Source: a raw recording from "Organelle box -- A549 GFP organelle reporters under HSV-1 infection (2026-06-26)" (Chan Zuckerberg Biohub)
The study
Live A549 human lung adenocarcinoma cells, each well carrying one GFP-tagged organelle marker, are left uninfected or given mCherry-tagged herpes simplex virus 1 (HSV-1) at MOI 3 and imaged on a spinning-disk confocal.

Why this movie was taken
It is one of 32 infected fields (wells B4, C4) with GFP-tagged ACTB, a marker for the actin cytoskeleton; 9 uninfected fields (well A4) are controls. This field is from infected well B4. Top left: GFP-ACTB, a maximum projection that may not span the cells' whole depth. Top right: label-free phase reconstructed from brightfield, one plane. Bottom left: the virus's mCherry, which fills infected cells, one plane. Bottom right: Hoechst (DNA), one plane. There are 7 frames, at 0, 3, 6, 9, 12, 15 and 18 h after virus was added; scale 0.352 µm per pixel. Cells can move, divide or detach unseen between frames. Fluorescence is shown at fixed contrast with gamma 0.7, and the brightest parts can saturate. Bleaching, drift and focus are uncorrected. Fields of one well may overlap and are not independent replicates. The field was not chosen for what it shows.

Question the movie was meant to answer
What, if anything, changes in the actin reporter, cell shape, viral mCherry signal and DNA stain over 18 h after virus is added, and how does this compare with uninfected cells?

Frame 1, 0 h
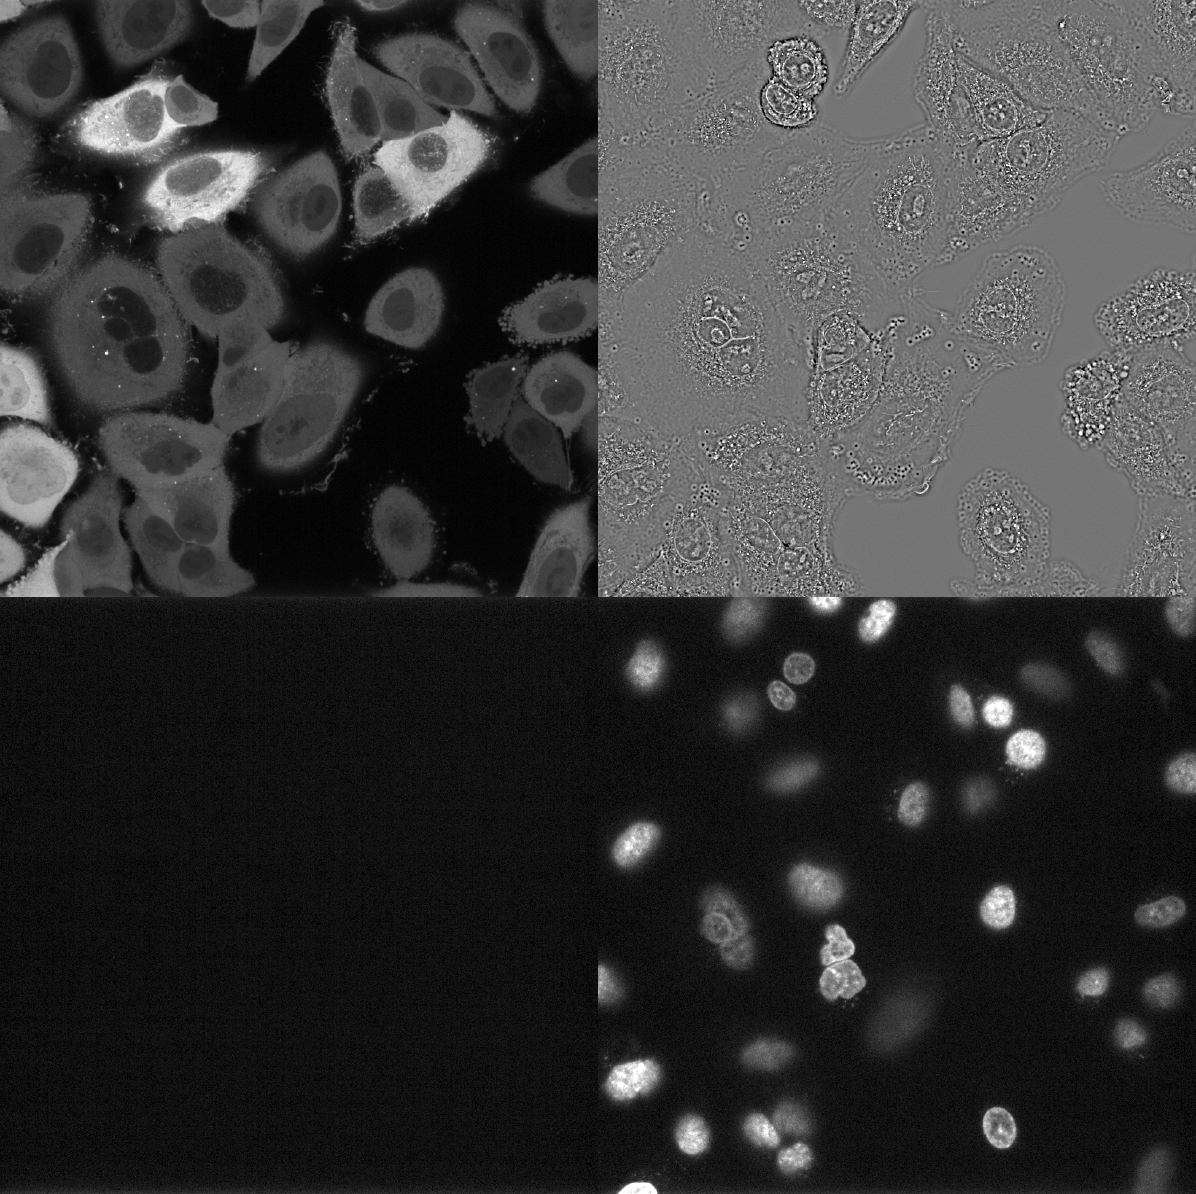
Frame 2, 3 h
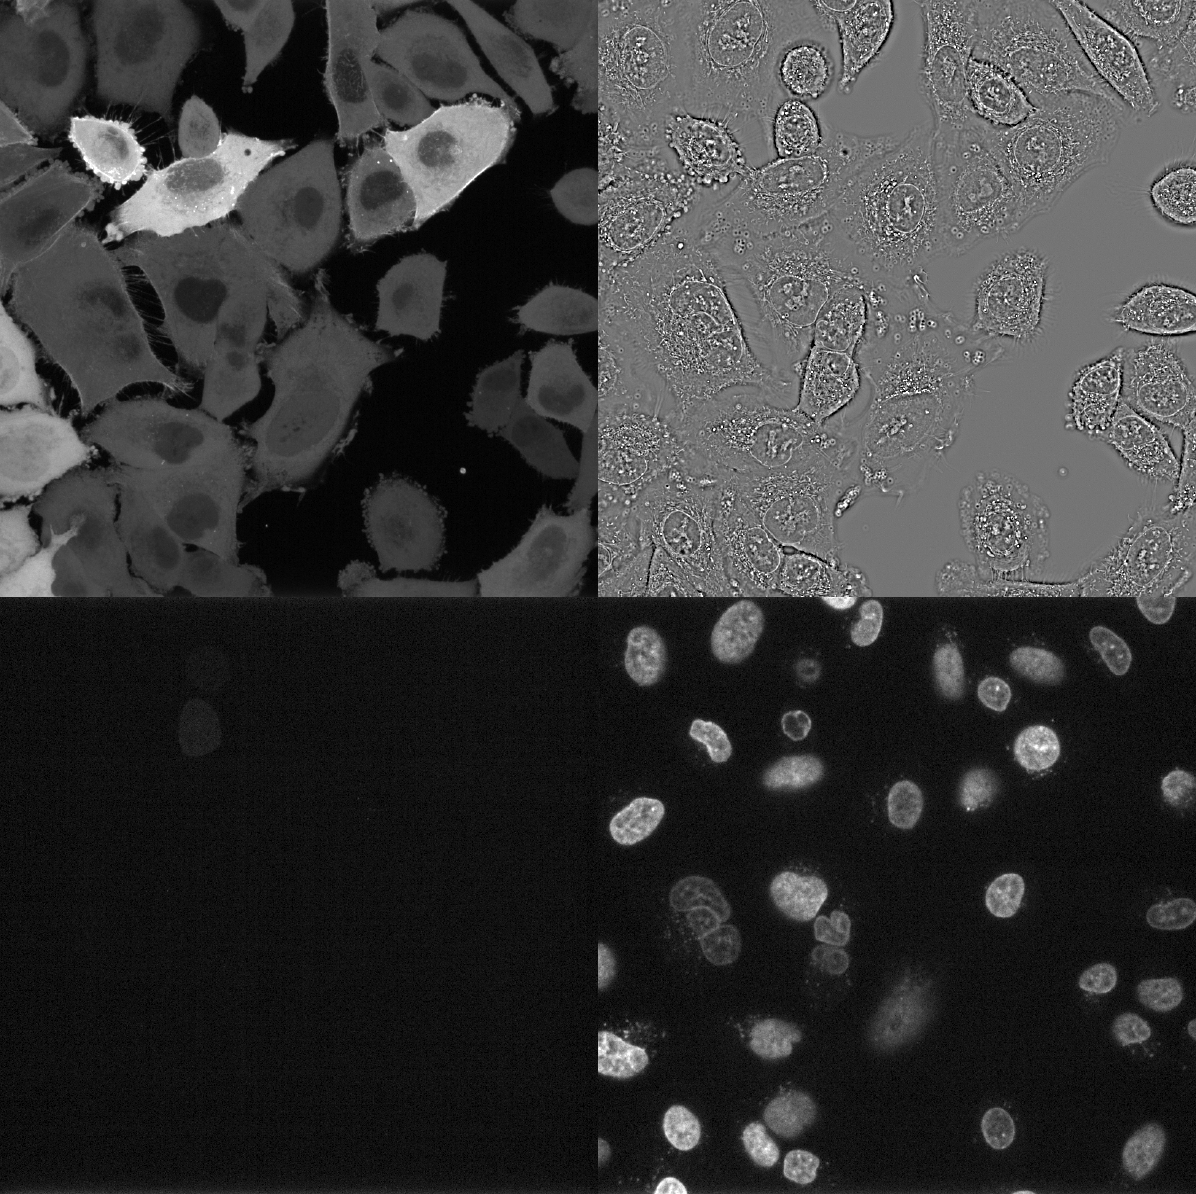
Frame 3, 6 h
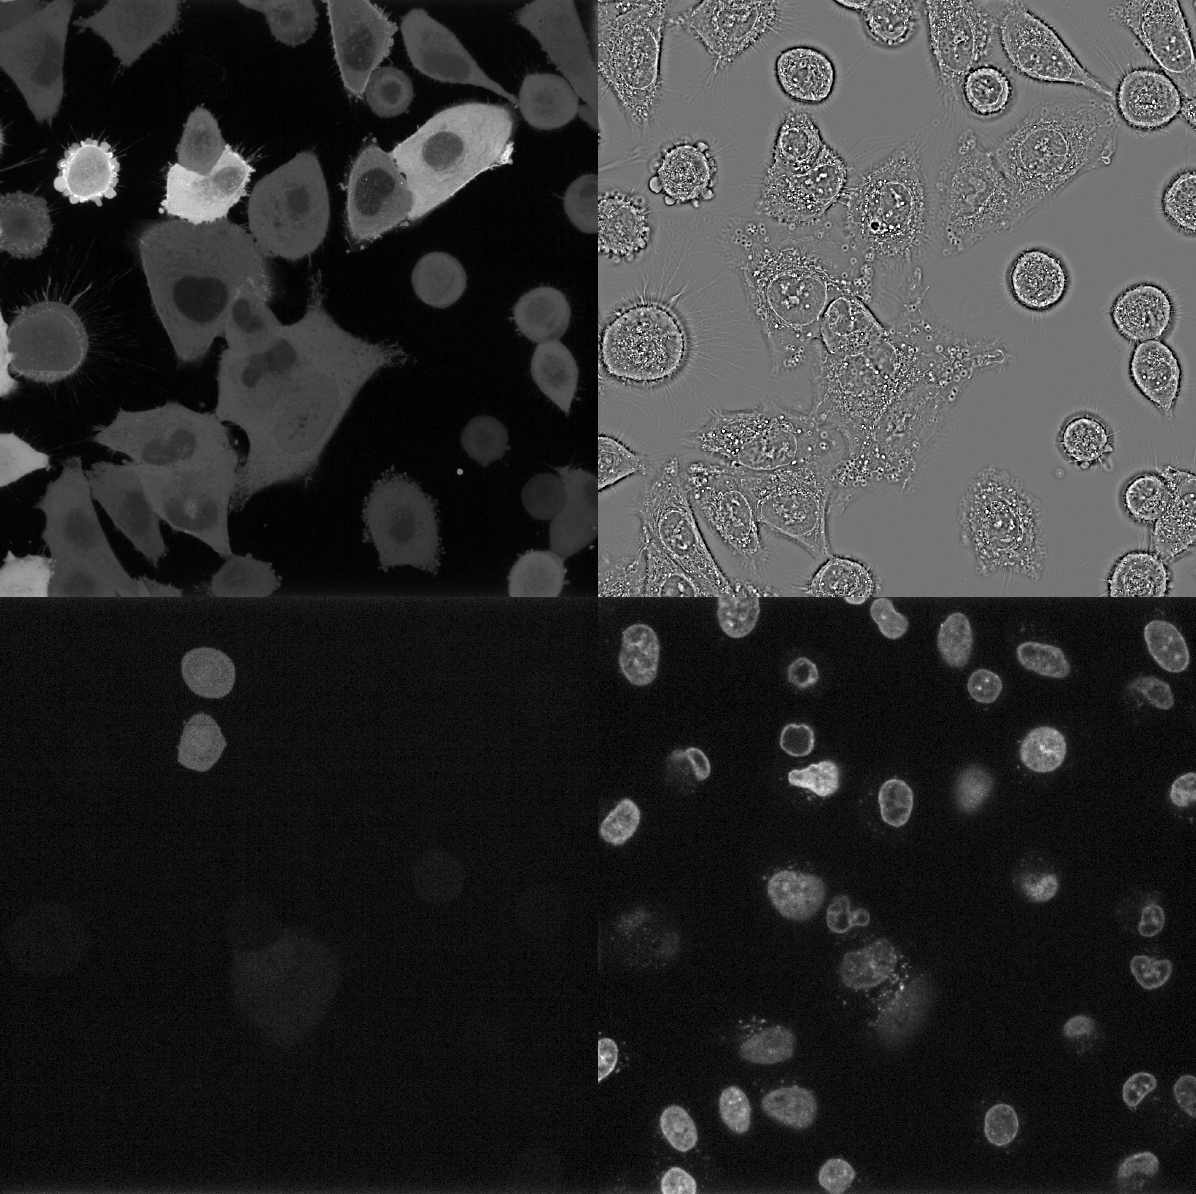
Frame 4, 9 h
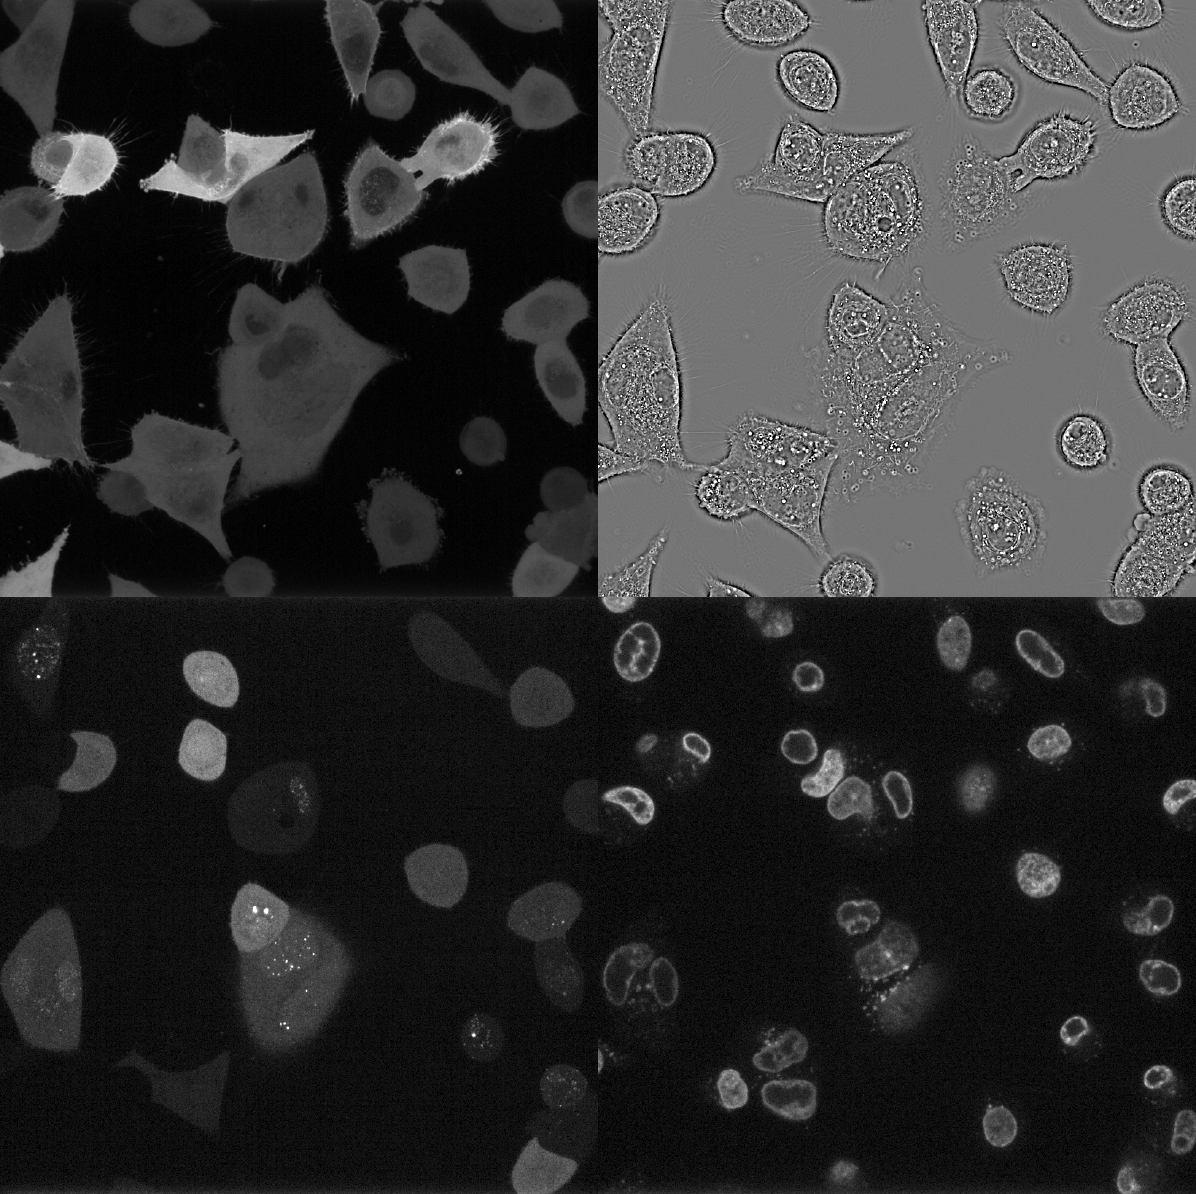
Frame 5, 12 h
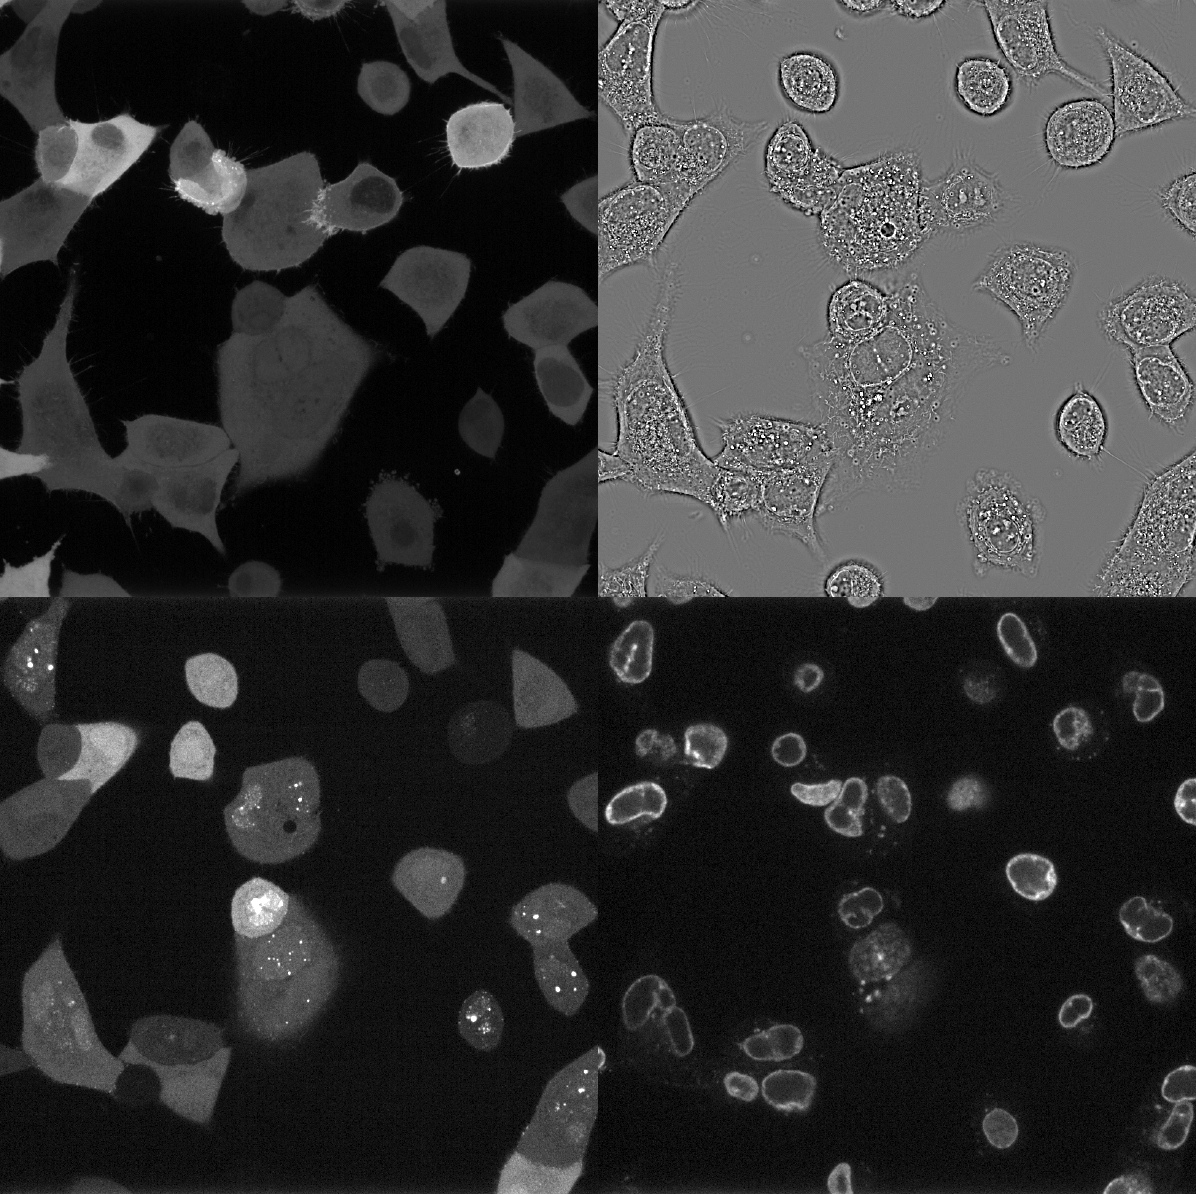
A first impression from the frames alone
A wave of rounding precedes detectable viral mCherry in most cells, and single cells then respread as mCherry rises. Seen: between 3 and 6 h many cells round or contract and the sheet opens, while only about a quarter of nuclei lie in mCherry-positive cells. By 9 h the multinucleate cell has respread and the isolated cell has regained corners, both with more mCherry. Earlier measurement: the isolated cell goes from about 610 to 300 to 620 µm² between 3, 6 and 12 h. Known: HSV-1 cytopathic rounding is usually described as progressive and linked to viral gene expression. Inference: an early pulse of contraction or adhesion loss, from entry signalling, immediate-early products below detection or the inoculum, may be separate from late cytopathic change and partly reversed during infection. Uninfected interphase cells show no such wave, but they come from one well.

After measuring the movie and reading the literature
Infected cells shrink, then partly spread again
Lung cells infected with herpes simplex virus usually pull in around the time the virus's red marker first appears in them, and most tracked cells (48 of 60) cover more area six hours later, though what causes the shrinking was not tested.

The experiments that would settle cause were not available: no documented mock inoculum, no inactivated virus, no immediate-early reporter, no myosin inhibition, and only one image every 3 h. What follows is about timing.

Infected A549 cells retract. In 4 of 4 infected fields from two wells, covered area falls from 0.63-0.74 to 0.36-0.45 by 9 h; in 2 of 2 uninfected fields it rises. Fully rounded cells are a minority, 20 of 93 at 6 h. The reader's isolated cell checks out: 623, 313 and 634 µm² at 3, 6 and 12 h.

The claim that rounding precedes visible mCherry in most cells is not upheld as stated. At 6 h, 14 of 20 rounded cells are already faintly positive against 25 of 73 others, including both named cells; at 3 h, 10 of 12 are still negative. In 24 hand-chosen tracks rounding came before onset in 11, with it in 12 and after it in 1.

Timing follows each cell's own infection better than the clock alone. Median area is smallest at 6, 9 and 12 h in tracks whose mCherry appears at 6, 9 and 12 h (26, 20, 11 tracks). None of 1,500 within-movie shuffles gives as strong a link, and a high mCherry cut preserves it one frame earlier. After onset, area is larger 6 h later in 48 of 60 tracks. I infer retraction tied to entry into viral gene expression, then partial respreading.

Several results limit this. Later-onset groups also shrink between 3 and 6 h, before mCherry appears, so a shared component remains possible. The 9 h group shrinks without becoming very circular. Of three tracks that never cross the mCherry cut, one contracts clearly. Compared with clock-matched cells, the later gain is small: none at +3 h and 1.06-fold at +6 h. Phase texture stays raised, 12 of 60 tracks do not recover, and the isolated cell shrinks again by 18 h.

Imaging could contribute. A GFP projection should not make a spread cell look small unless thin edges fall below threshold or outside its depth. The single mCherry plane favours tall cells and can make positivity coincide with compactness; this may inflate both the link and the recovery counts. Touching cells have approximate areas, and tracks were checked only in galleries.

There is no source paper. Vaccinia is known to contract cells and let them respread; an HSV-1 staging study places rounding late, with no reversal in the passages read. What may be new is the HSV-1 case and its link to single-cell onset, within a search limited to open papers.

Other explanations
1. Shared pulse from inoculum, entry signalling or medium change: about 0.2 as main cause, and a partial contribution is not excluded. For: fields contract together; later-onset groups already lose area at 3-6 h; one cell below the mCherry cut contracts; no mock inoculum is documented. Against: area minima fall at 6, 9 or 12 h with each group's mCherry onset, and some cells first round at 12-15 h. Entry can be staggered, so signalling tied to each cell's entry also fits.
2. Detection bias: a rounded, taller cell fills the single mCherry plane and turns positive when compact. Real contributor; sole cause of the timing link about 0.1. It could also inflate the paired 49/63 and 48/60 recovery counts, which start from the onset frame. Against: the link survives a >50-unit cut, with the dip one frame earlier.
3. Ordinary progressive cytopathic rounding: fits the 12/60 tracks without area recovery, cells that stay round (C4_14 track 12, main track 3) and the isolated cell's re-shrinking by 18 h; does not fit the 48/60.
4. Mitosis: could explain single rounded cells, not the field effect; controls show 0-1 rounded cells per time point at 3-12 h.
5. GFP fading, focus or thresholding: fading would lower area steadily, not produce recovery; phase shows the same shapes. Focus differs between 0 and 3 h.

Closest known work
Nearest: PMC5425256 (opened, passages): vaccinia contracts HeLa cells, maximal at about 3 h 40 min, 'after which time infected cells begin to respread', driven by F11 through RhoC-ROCK. Same: early virus-driven contraction, then respreading. Differs: poxvirus, with mechanism tested; timed by the clock in the passages read. Left as new: the same kind of cycle in HSV-1-infected A549 cells, with timing related to each cell's reporter onset.
PMC7948757 (opened, passages): dual-fluorescent HSV-1 staging; cells usually start to round in stage 3, when late gene gC appears, and are rounded and blebbing in stage 4. Same: HSV-1, viral reporter, actin. Differs: rounding placed late, no reversal in the passages read.
PMC5676043 (opened, passages): time-lapse of single HSV-1-infected cells, with size and roundness as possible predictors of viral expression; no transient rounding in the passages read.
PMC5671993 (opened, passages): HSV-1 onset can vary by more than 3 h between cells, consistent with the spread here; no shape result found.
PMC2882321 (opened, passages): ICP0 dismantles microtubules; no rounding passage found.
PMC5381265 (abstract only): real-time impedance of felid herpesvirus infection; may hold related kinetics, not checked.

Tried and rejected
Isolated-cell statistics: too few cells per frame. Global-background mCherry: biased by bright top and bottom rows, replaced by a local background. Multinucleate cell area: segmentation splits it. Recovery of phase texture: not seen. Rounded cells versus mCherry at 9 h: no association (13/20 v 48/67, p=0.59), nor at 12 h (11/13 v 60/67). Clock-corrected excess area at +3 h: none (p=0.85). At a >10 cut the dip at onset is weaker (0.89x, p=0.005) than one frame earlier (0.83x). Of 31 hand-chosen tracks, 6 never met the rounding score and 1 never crossed the mCherry cut, leaving 24; that set was picked for visible shape change, so its counts are descriptive. The first draft said that never-positive cells do not round; with 3 such tracks and one clear contraction, that is withdrawn. Searches on cytomegalovirus rounding and HSV adhesion loss found nothing directly relevant.

